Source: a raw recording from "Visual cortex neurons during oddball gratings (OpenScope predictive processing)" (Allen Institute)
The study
An OpenScope predictive-processing project films neurons in primary visual cortex (VISp) of an awake, head-fixed male mouse while gratings are shown in oddball and control blocks. Neurons of all classes (Snap25-Cre) carry ribosome-tethered, cell-body-targeted jGCaMP8s (grey, brighter with activity).

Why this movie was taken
It is a randomly drawn window of the oddball block, starting 10.2 min into a 73 min session, and may be uneventful. The same full-field 0 deg grating drifting at 2 Hz is shown for about 0.35 s, with onsets 0.7006 s apart, the first at -0.28 s. Deviants (0.37 s each): omission at 21.4, 27.0 and 51.6 s; halted drift at 22.8 and 45.3 s. One two-photon plane, 61 µm deep, 0.78 µm per pixel; 189 frames, 0 to 59.5 s, about 0.32 s apart. Motion- and crosstalk-corrected 9.48 Hz frames were averaged in threes, blurred 2 px and shown at one fixed contrast (gamma 0.7), so brightness is not linear in fluorescence and each grating spans only about one frame. Running speed is not included.

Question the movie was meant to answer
Does the activity of these neurons change with the repeated grating, or around omissions and halts, and if so, in which cells and when?

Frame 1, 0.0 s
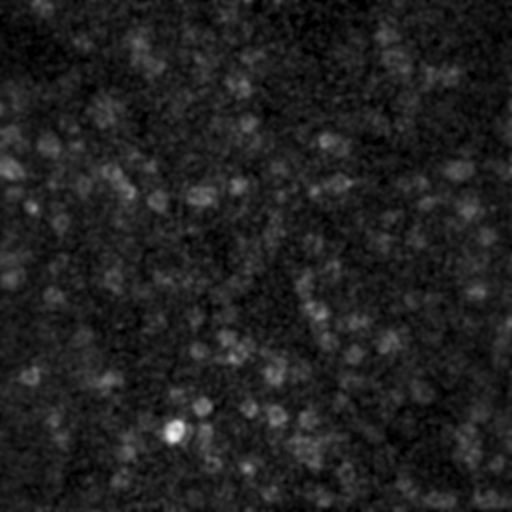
The system is a patch of superficial primary visual cortex in an awake mouse, 61 µm down, probably around the border of layers 1 and 2. Pan-neuronal Snap25-Cre means that excitatory cells and interneurons can both be labelled, and the frame cannot tell them apart. When a neuron fires, calcium enters through voltage-gated channels, binds jGCaMP8s and brightens it; ribosome tethering keeps the sensor in the soma, so several cells near the brightest one appear as rings around a darker nucleus.

In V1 generally, retinal drive arriving through the thalamus is shaped by local inhibition, by feedback arriving largely in layer 1, and by arousal and running. Repeating one grating should let the circuit adapt or build an expectation; omissions and halts then test whether any cells signal its violation.

The first grating began 0.28 s earlier and is just ending. Most visible somata are dim, consistent with sparse firing, while one neuron far outshines its neighbours and is probably spiking or still clearing calcium from a recent burst. High sensor expression could also contribute, since resting brightness varies from cell to cell. A single frame cannot link its signal to the grating; that needs repeated, time-locked changes.

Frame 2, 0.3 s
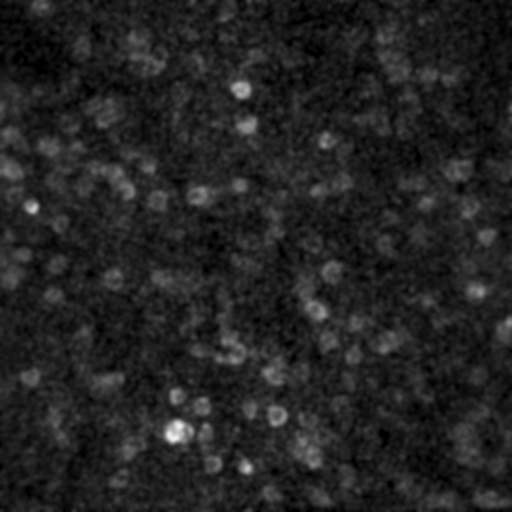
A few neurons have become more active while most of the population stays dim. Two neighbouring somata clearly brighten, probably as spikes let in calcium, and a ring-shaped cell beside the brightest neuron also becomes visible, as does another just above it. The brightest neuron itself stays high, so it is either still firing, clearing calcium slowly, or simply rich in sensor; 0.3 s is too short to separate these.

The first grating ended near 0.07 s and the next starts near 0.42 s, so these rises could be late or offset responses to the first grating. Spontaneous firing or an arousal-related change is equally possible, and frame averaging blurs the timing. Many rings also look crisper than before, so a small axial shift of the brain may contribute to the weaker increases. Neither adaptation nor expectation can be judged before the grating has repeated.

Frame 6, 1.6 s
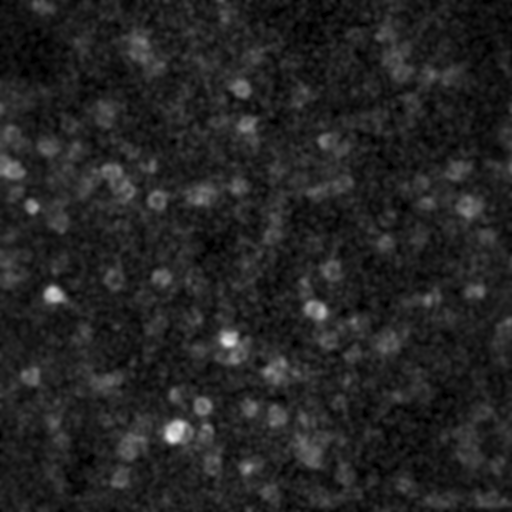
A small, changing set of neurons fires while most of the population stays quiet. One soma, barely visible until 0.6 s, brightens by 0.9 s, dips slightly and climbs higher at 1.6 s. Its rises follow the second and third gratings, so this could be a delayed or offset response that sums as calcium persists between cycles, but two cycles could match by chance. A ringed cell nearer the middle shows a similar, weaker alternation. Another soma, in a tight cluster, jumps only at 1.6 s, just after the third grating; having skipped the second, it probably fired a brief burst, driven or spontaneous.

The two neighbours bright at 0.3 s have dimmed, as expected when calcium clears. The brightest neuron stays high over 1.6 s, too long for one brief spike's calcium tail, which favours continued firing or high sensor content. With new cells joining as others fade, the population shows no uniform adaptation yet.

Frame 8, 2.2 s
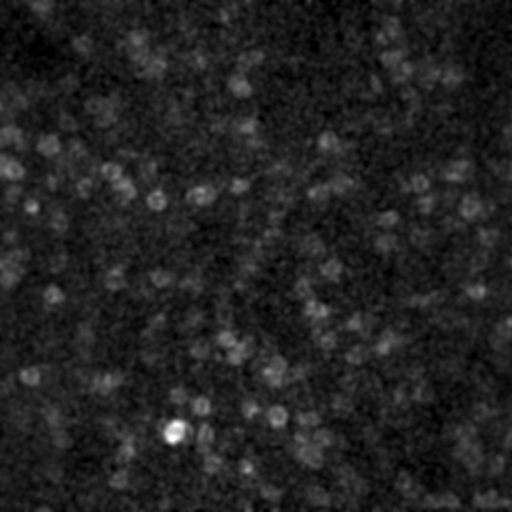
The neurons that fired around the third grating have fallen back, and no comparably strong new burst replaces them. The soma in the tight cluster and the ringed cell nearer the middle lose most of their excess signal by 1.9 s, as if a short burst ended and pumps cleared the calcium while jGCaMP8s released it. The soma that had climbed over two cycles declines more gradually through 2.2 s, probably because it started with more calcium or fired a few more spikes.

The fourth grating ran from 1.82 to 2.17 s, yet none of these three cells rebounds by 2.2 s, close to the phase of their earlier rises. This weakens the earlier suggestion of a response on every cycle, although a slightly later peak could still follow. Rapid adaptation, trial-to-trial variability or coincidental spontaneous firing could explain the miss. The brightest neuron rises slightly during this grating, by about 10% from 1.6 to 1.9 s. Having swung between about 0.96 and 1.45 times its usual signal since the start, it is not simply steady, but a few cycles cannot show whether it follows the gratings.

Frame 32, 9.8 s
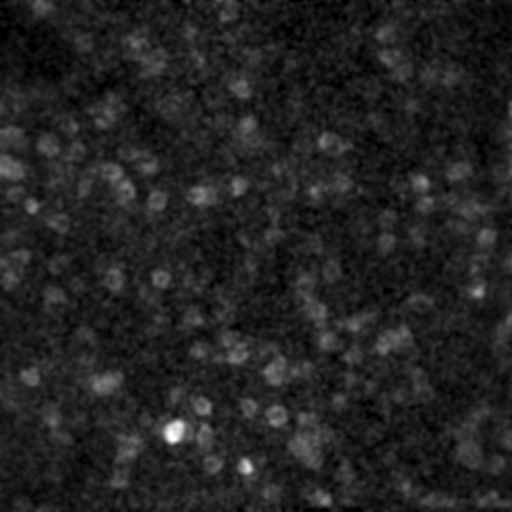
The population stays sparsely active through eleven more identical gratings, but between 8.5 and 9.2 s several scattered neurons become active together. A small, compact soma below the brightest neuron doubles its signal from 8.2 to 8.5 s and stays high at 9.8 s. Calcium from one brief spike should fall within that time, so it probably fires repeatedly. Meanwhile a second compact soma near the left edge nearly doubles at 8.9 s, a cell below it triples, and somata toward the right edge rise two- to threefold; most are fading by 9.8 s. No deviant has occurred, so a shared cause would have to be the ordinary grating, arousal, running or feedback, and one episode could still be chance.

A ringed neuron just above the brightest one is raised only from 6.0 to 6.6 s, consistent with a short burst whose calcium was then cleared. The brightest neuron swings between about 0.8 and 1.4 times its usual signal, often from one sample to the next. A grating cycle spans just over two samples, so visually driven firing could make it alternate, as could spontaneous bursts.

Most somata neither fade nor rise steadily, so no population-wide adaptation is visible.

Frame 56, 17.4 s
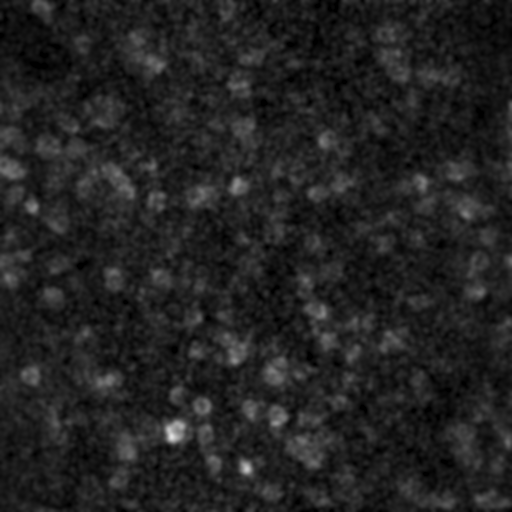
Firing stays sparse through eleven more identical gratings, with bursts in single cells and one prolonged bout. The small compact soma below the brightest neuron stays mostly at 1.3 to 2 times its usual signal throughout, so it probably keeps firing rather than clearing one burst. One soma in the upper part of the patch, modest until 12.3 s, doubles by 12.7 s, dips at 13.3 s, flares almost threefold at 13.6 s and is near its earlier level by about 14 s. Calcium probably entered in two or more bursts and was cleared quickly once firing stopped. A ringed neuron nearer the middle, faint for several seconds, doubles at 16.1 s and fades by 17.4 s.

The strongest flare falls about 0.2 s after a grating ends and the ringed cell's during one, but neither recurs on every cycle, so they could be occasional visual responses or spontaneous firing. Most neurons show no shared decline, and expectation remains untested before the first omission.

The brightest neuron alternates between about 0.9 and 1.4 times its usual signal, with dips at 12.3 and 17.4 s among many others. The ringed neuron just above it stays near its usual level at 17.4 s, so the two are not trading places through axial movement; changing activity is likelier.

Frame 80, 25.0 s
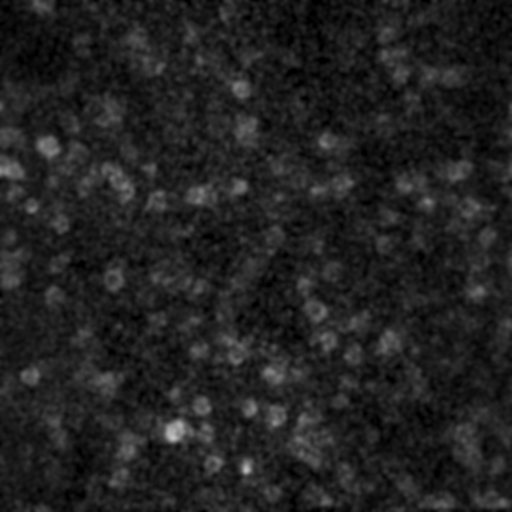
The first omission (21.4 s) is followed by activity in a scattered subset of neurons while the brightest neuron falls to its lowest level so far. From about 0.4 to 1.1 s after onset, the compact soma near the left edge climbs to twice its usual signal, a soma lower on that edge nearly doubles at 22.2 s, a ringed cell in the upper left doubles, and somata toward the right edge and right of the middle rise about 1.5-fold. Several rise before the grating returns near 22.14 s. They may signal the missing stimulus or respond to the longer gap, and arousal or movement is possible; one trial cannot separate these.

The brightest neuron drops to about 0.6 of its usual signal at 21.8 and 22.2 s and rebounds to 1.4 by 22.5 s, about 0.3 s after the grating returns. Loss of visual drive would explain this, so some of its earlier firing was probably grating-evoked. Nearby rings hold steady, which argues against axial movement.

After the halt (22.8 s) the brightest neuron stays high and a soma toward the right edge nearly triples at 23.1 s, but it rose similarly at 22.5 s after an ordinary grating. The left-edge soma above the compact one peaks briefly at 21.8, 23.7 and 25.0 s and also did so at 19.3 s, so its post-halt peak is not specific. The lower compact soma's long bout ends by 23.4 s.

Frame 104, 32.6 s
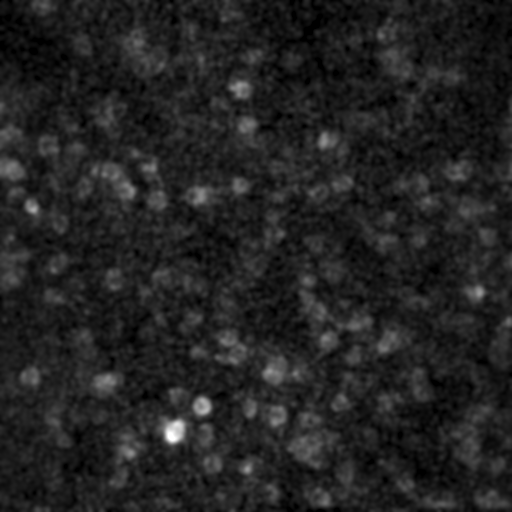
The second omission (27.0 s) again activates a scattered group of neurons, several of them the same ones as before. A soma right of the middle begins to rise at 27.2 s and peaks at 27.5 s, before the grating returns near 27.74 s. By 27.8 s the compact left-edge soma and a soma near the right edge reach about 1.7 times their usual signal, and another near the bottom left nearly doubles. Most are back near baseline by 28.8 s. Two matching trials make chance less likely and favour a response tied to the omission, through a prediction-related signal, the longer gap, or arousal it triggers.

The brightest neuron sits at about 0.65 of its usual signal at 27.5 and 27.8 s and recovers by 28.2 s, about 0.4 s after the grating returns. This fits lost visual drive, but it was already subdued from 26.6 s and dips again at 29.1 to 29.7 s under ordinary gratings, so slower fluctuations contribute.

Two other somata, a ringed one near the middle and one in the upper patch, flare at 26.3 s, before the omission, and fade. The compact left-edge soma also flares at 30.7 s without a deviant, so it is not omission-specific. By 32.6 s the brightest neuron and the ringed one just above it rise together while nearby rings stay steady; shared input or coincidence could explain it.

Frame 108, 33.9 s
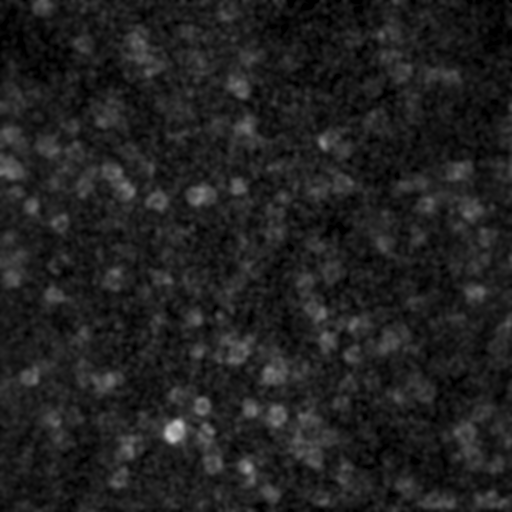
The joint bout in the brightest neuron and the ringed neuron just above it is winding down. The ringed cell loses nearly all its excess within about 0.6 s, and the brightest one holds until 32.9 s, drops by 33.2 s, partly recovers at 33.5 s and eases again by 33.9 s. Their shared decline fits the shared-input idea, though two cells in one bout could still be coincidence. Firing probably tapers while pumps clear the calcium. The compact soma near the left edge also loses its excess by 33.2 s.

Meanwhile three other somata flare near 33.2 s: one near the bottom edge, which doubles, one toward the left edge, and one right of the middle. All are weaker by 33.9 s, as after short bursts. The peak comes about 0.2 s after a grating ends, but none repeats it at the same phase of the next cycle, so these cells do not respond on every cycle. No deviant occurs here, so these bursts show how variable activity is under the repeated grating alone.

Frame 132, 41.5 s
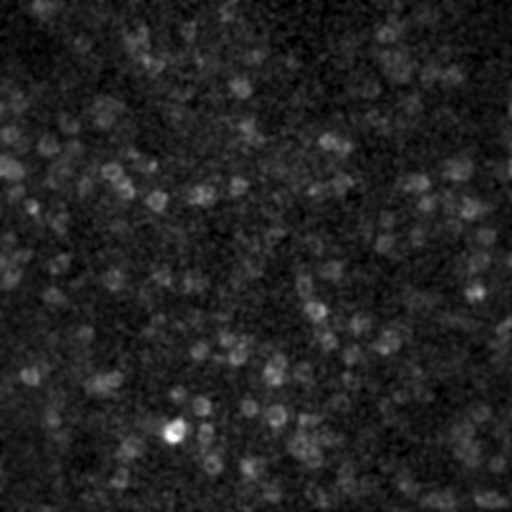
The brightest neuron and its ringed neighbour fire in separate, repeated bouts through about eleven gratings. The ringed cell bursts at 35.8, 37.3 and 38.3 to 38.6 s, each time to about 1.6 times its usual signal. The brightest neuron joins clearly only at 35.8 s and stays near or below its usual level through the other two. At 41.5 s it jumps to about 1.35 times that level while the ringed cell stays modest. Their joint bout near 32 s now looks less like a fixed shared drive and more like occasional co-activation or coincidence. Nearby rings hold steady, which makes an axial shift an unlikely cause.

A soma near the bottom edge flares at 35.1, 36.1 and most strongly at 37.3 s, when it rises to about 2.7 times its usual signal, and one in the upper patch is raised repeatedly from 34.5 s, doubling at 36.1 s. Each fades between peaks, as in repeated short bursts. At 41.5 s a soma right of the middle and one toward the right edge also brighten, just after a grating ends.

No deviant occurs here, so these bursts reflect variable visual responses, spontaneous firing or changes of state. No population-wide decline points to adaptation.

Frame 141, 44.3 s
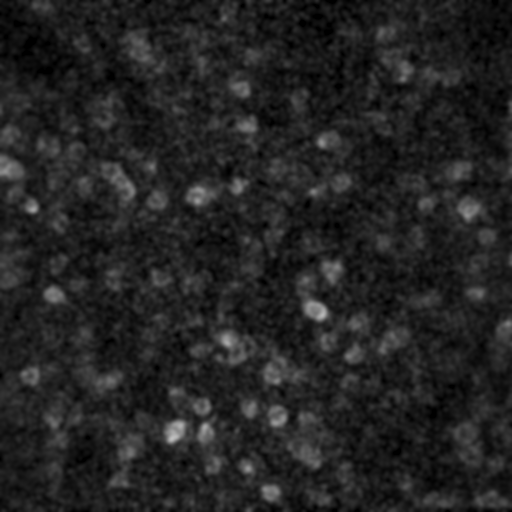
The brightest neuron's burst peaks at 41.8 s and then subsides in steps. Its signal falls sharply by 42.4 s, is lowest at 43.0 s and partly rebounds at 43.4 to 43.7 s, so it probably fired again before calcium had fully cleared. Neighbouring rings do not follow this course, which favours real activity over axial movement.

Activity then appears in other neurons. The soma right of the middle, faint at 42.4 s, is clearly bright at 43.7 and 44.3 s, suggesting several spikes. The bottom-edge soma flares at 42.4 s, fades by 43.4 s and flares again at 43.7 s. These flares follow gratings by roughly 0.2 to 0.3 s, but it is weaker at a similar phase at 43.0 s, so it does not respond on every cycle.

By 44.3 s, a few scattered somata also brighten, just after a grating ends. Loose co-activation by vision or arousal is possible, but one frame cannot exclude chance. All this precedes the 45.3 s halt, so signal remaining then should not be credited to it.

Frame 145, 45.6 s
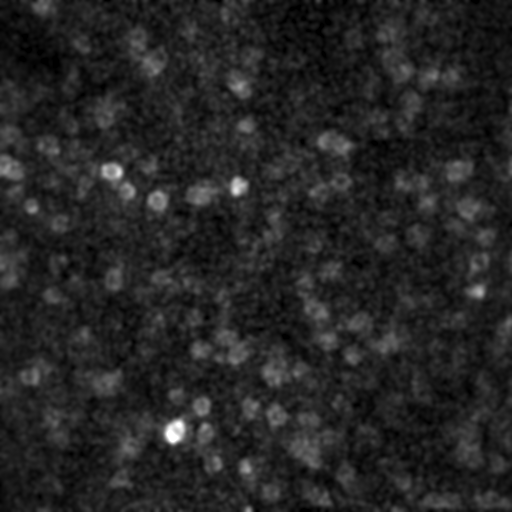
Around the second halt (45.3 s), many more neurons become active at once than under most gratings. The cells raised at 44.3 s, including the soma right of the middle, mostly dim by 44.6 to 44.9 s, so their brief co-activation was not a response to every cycle.

At 45.6 s, about 0.3 s after the halt began, overall brightness rises to the highest level so far, more than three standard deviations above its average. Two somata left of and above the middle reach about 2.5 times their usual signal, a ringed cell between them nearly doubles, and a soma toward the upper right doubles. New spiking at this latency suits a visual response, but motion mismatch, response to the static pattern, arousal and chance remain possible. One of the two may already have been rising slightly at 45.3 s, too early to credit securely to the halt.

The brightest neuron also jumps, to about 1.5 times its usual signal, while the ring above it stays modest. It was similarly high after the first halt, so the stationary pattern is apparently no barrier to its firing, but its bout at 41.5 s without a deviant argues against halt specificity. The cells that rose most after the first halt do not lead here, so the halt response has not repeated in the same cells.

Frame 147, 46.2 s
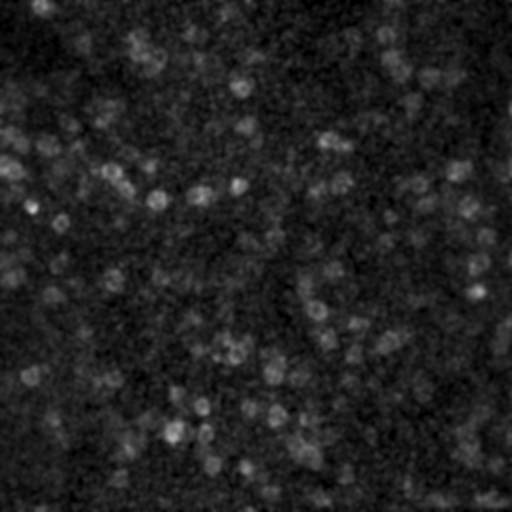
The burst that accompanied the halt is already subsiding, so these neurons probably fired briefly rather than entering a sustained mismatch state. The brightest neuron drops sharply by 45.9 s and again by 46.2 s while its neighbouring rings hold, as expected when firing slows and calcium is cleared. Of the two somata that flared left of and above the middle, the one nearer the middle fades by 45.9 s. The other stays high until then before falling, perhaps after a few more spikes. The ordinary grating that began near 45.96 s has not re-excited either by 46.2 s.

The compact soma near the left edge instead climbs at 45.9 s and stays bright, 0.6 to 0.9 s after halt onset. It had fallen at a similar delay after the first halt and has fired without deviants, so chance or spontaneous firing is likely. The left-edge soma above it shows no clear rise at the delay when it was bright after the first halt, weakening a reliable halt response.

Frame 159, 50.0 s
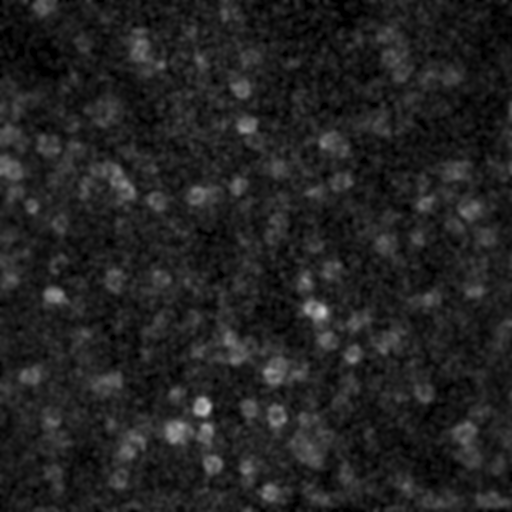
The brightest neuron fires again during ordinary gratings, then falls quiet as a different scattered set of cells becomes active. It rebounds by 46.8 s, eases at 47.5 s and peaks at 48.1 s, so calcium probably arrives in repeated bursts, then declines to 50.0 s as firing slows and calcium is cleared. Another strong bout without a new deviant further weakens a halt-specific reading of its 45.6 s jump. The compact soma near the left edge has lost most of its excess by 46.8 s, consistent with a short burst.

At 50.0 s the ringed neuron just above the brightest one flares, as do a site right of the middle and a soma in the upper patch. A soma toward the left edge, already raised at 48.7 s, is bright too. Several rings look crisper, so axial movement may contribute, but these flares are more selective. They fall about 0.2 s after a grating ends, though vision, arousal and chance remain possible. They precede the 51.6 s omission, so residual signal should not be credited to it.

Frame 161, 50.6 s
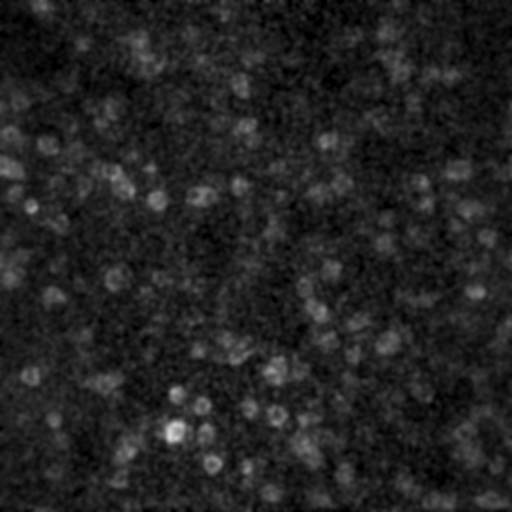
The set of active neurons turns over again within 0.6 s. The cells that flared at 50.0 s (the ringed neuron just above the brightest one, the site right of the middle and the upper-patch soma) lose much of their excess by 50.3 s, as calcium clears after short bursts. Several rings blur at that moment, so axial movement may exaggerate the drop. By 50.6 s nearby rings are crisp again yet these cells stay modest, so most of the decline is probably real.

The brightest neuron meanwhile recovers from one of its lowest levels. It is still low at 50.3 s, about two-thirds of its usual signal, and only regains that usual level by 50.6 s, so firing is resuming rather than peaking. A small soma just above it nearly doubles, and the compact left-edge soma and a ringed cell left of the middle rise more modestly. This suggests new spiking near the end of the 50.16 s grating. The preceding sample at 50.0 s fell at nearly the same phase of the previous cycle with different cells active, so these cells do not respond to every grating. Any signal here precedes the omission.

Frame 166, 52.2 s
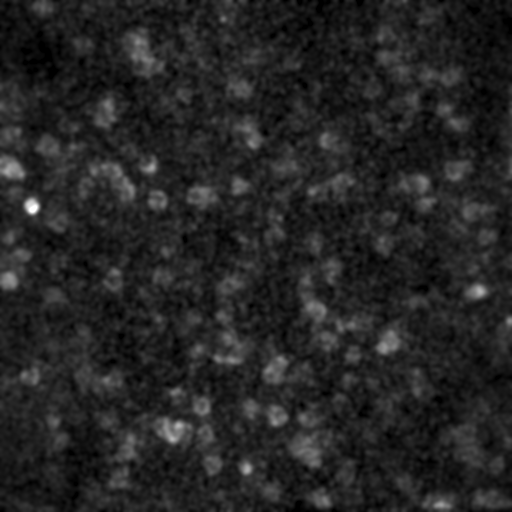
The third omission (51.6 s) strongly activates the scattered neurons that rose after the first two, while the brightest neuron falls low again. At 52.2 s, about 0.6 s after onset, more cells are raised together than at any earlier time and overall brightness is about three standard deviations above its average. The compact soma near the left edge, modestly raised through 51.9 s, nearly triples, probably a fresh burst. A soma lower on that edge, a ringed cell in the upper left, an upper soma and others toward the right edge and right of the middle rise about twofold, and a normally dark cell near the upper right almost fourfold. The next grating starts only near 52.27 s, so it is unlikely to drive them.

Three matching trials make chance unlikely and tie this group to the omission, although arousal or movement triggered by it, or the longer gap itself, could be the route. The compact soma has also burst without deviants, so it is not exclusive to omissions.

The brightest neuron peaks at 51.0 s and falls over about 1.2 s to 0.65 of its usual signal. Its decline starts before the omission, as an earlier bout ends, but it reaches a similar low after every omission, as expected if the missing grating removes part of its drive. Nearby rings hold largely steady, which argues against axial movement as the main cause.

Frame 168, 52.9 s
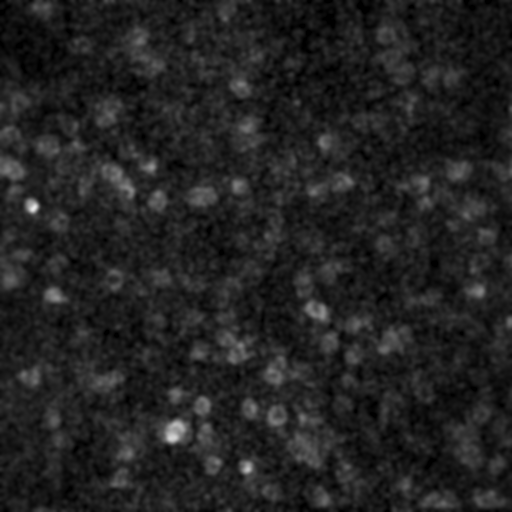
The brightest neuron fires again as the first grating after the omission plays. It nearly doubles from its post-omission low to a sharp bright ring at 52.5 s, about 0.3 s after that grating's onset near 52.27 s, then loses part of its signal by 52.9 s. A fresh burst probably let calcium in, with clearance beginning once firing slowed. It also recovered within about 0.3 to 0.4 s of the returning grating after both earlier omissions, which fits renewed visual drive; release from adaptation during the gap could add to it. Its outline also changes and a fainter patch beside it disappears, so axial movement may contribute, but nearby rings hold steady.

The cells raised after the omission wane at different rates: the lower left-edge soma falls most of the way by 52.5 s, while the compact soma holds through 52.5 s before easing. Overall brightness returns to its average by 52.9 s, so the group response lasts under a second. Meanwhile a soma toward the left edge and a ringed one right of the middle brighten at 52.9 s, about 0.2 s after the grating ended. The omission group and the brightest neuron thus change in opposite directions as the stimulus is lost and returns.

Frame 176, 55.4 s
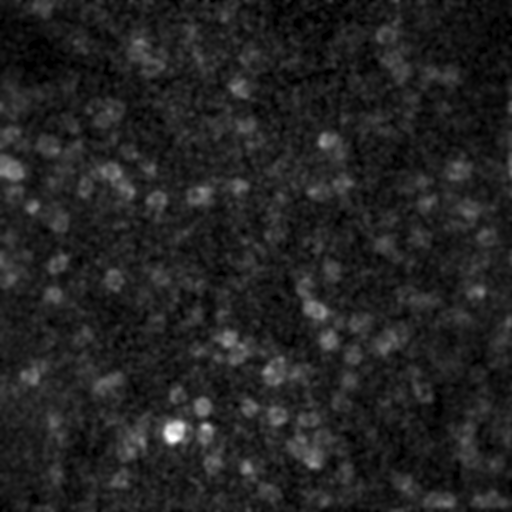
The brightest neuron fires in separate bursts while ordinary gratings continue, and the activity raised after the omission dies away. It climbs to a peak at 53.2 s, about 0.2 s into a grating, falls steeply by 53.5 s as firing slows and calcium is cleared, stays low to 54.1 s, then rebuilds to another high at 55.4 s, late in a later grating. It stayed much lower through the grating near 53.8 s, so any visual response varies from cycle to cycle. Neighbouring rings also look softer at 53.8 s, so axial movement may deepen that dip.

The ringed neuron just above it flares to about 1.7 times its usual signal at 54.1 s, while the brightest is still low, flares again at 54.7 s and fades by 55.1 s. This out-of-step start further weakens the idea of a fixed shared drive. A ring beside the brightest neuron then strengthens by 55.4 s, as does a ringed cell near the left edge.

The compact soma is briefly higher again at 53.2 s but loses most of its excess by 54.4 s, so its post-omission burst was transient. No shared rebound or adaptation is visible.

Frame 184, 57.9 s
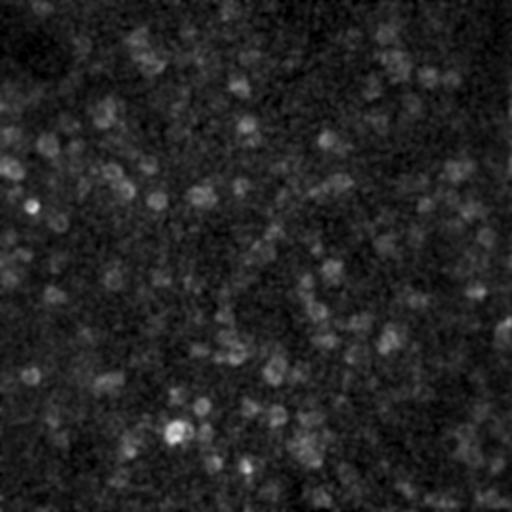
Several scattered neurons become active together at 57.9 s under an ordinary grating, among them the compact soma near the left edge. Its signal stays modest through 57.6 s and then nearly doubles, and overall brightness rises about two standard deviations above its average. More than six seconds after the omission, this shows that group activity, and this soma's bursts, need no deviant; arousal, running or chance could produce it. The rise is weaker than after the omission and falls around a grating onset, probably too early to be evoked by that grating, though frame averaging blurs the timing.

The brightest neuron eases from its 55.4 s peak, reaches a higher one at 56.0 s, dips, surges again at 56.7 s, drops by 57.0 s and partly rebuilds by 57.9 s. Both surges come about 0.2 s into a grating, as visual drive would predict. The ringed neuron just above it also rises at 56.7 s but fades more slowly; after their out-of-step bursts, this looks like occasional co-activation, through shared input or chance.

The small compact soma below the brightest neuron is raised from 56.0 to 56.7 s, at 57.3 s and again at 57.9 s, dimming in between. Most other somata stay dim without a common trend, so no population-wide adaptation is visible.

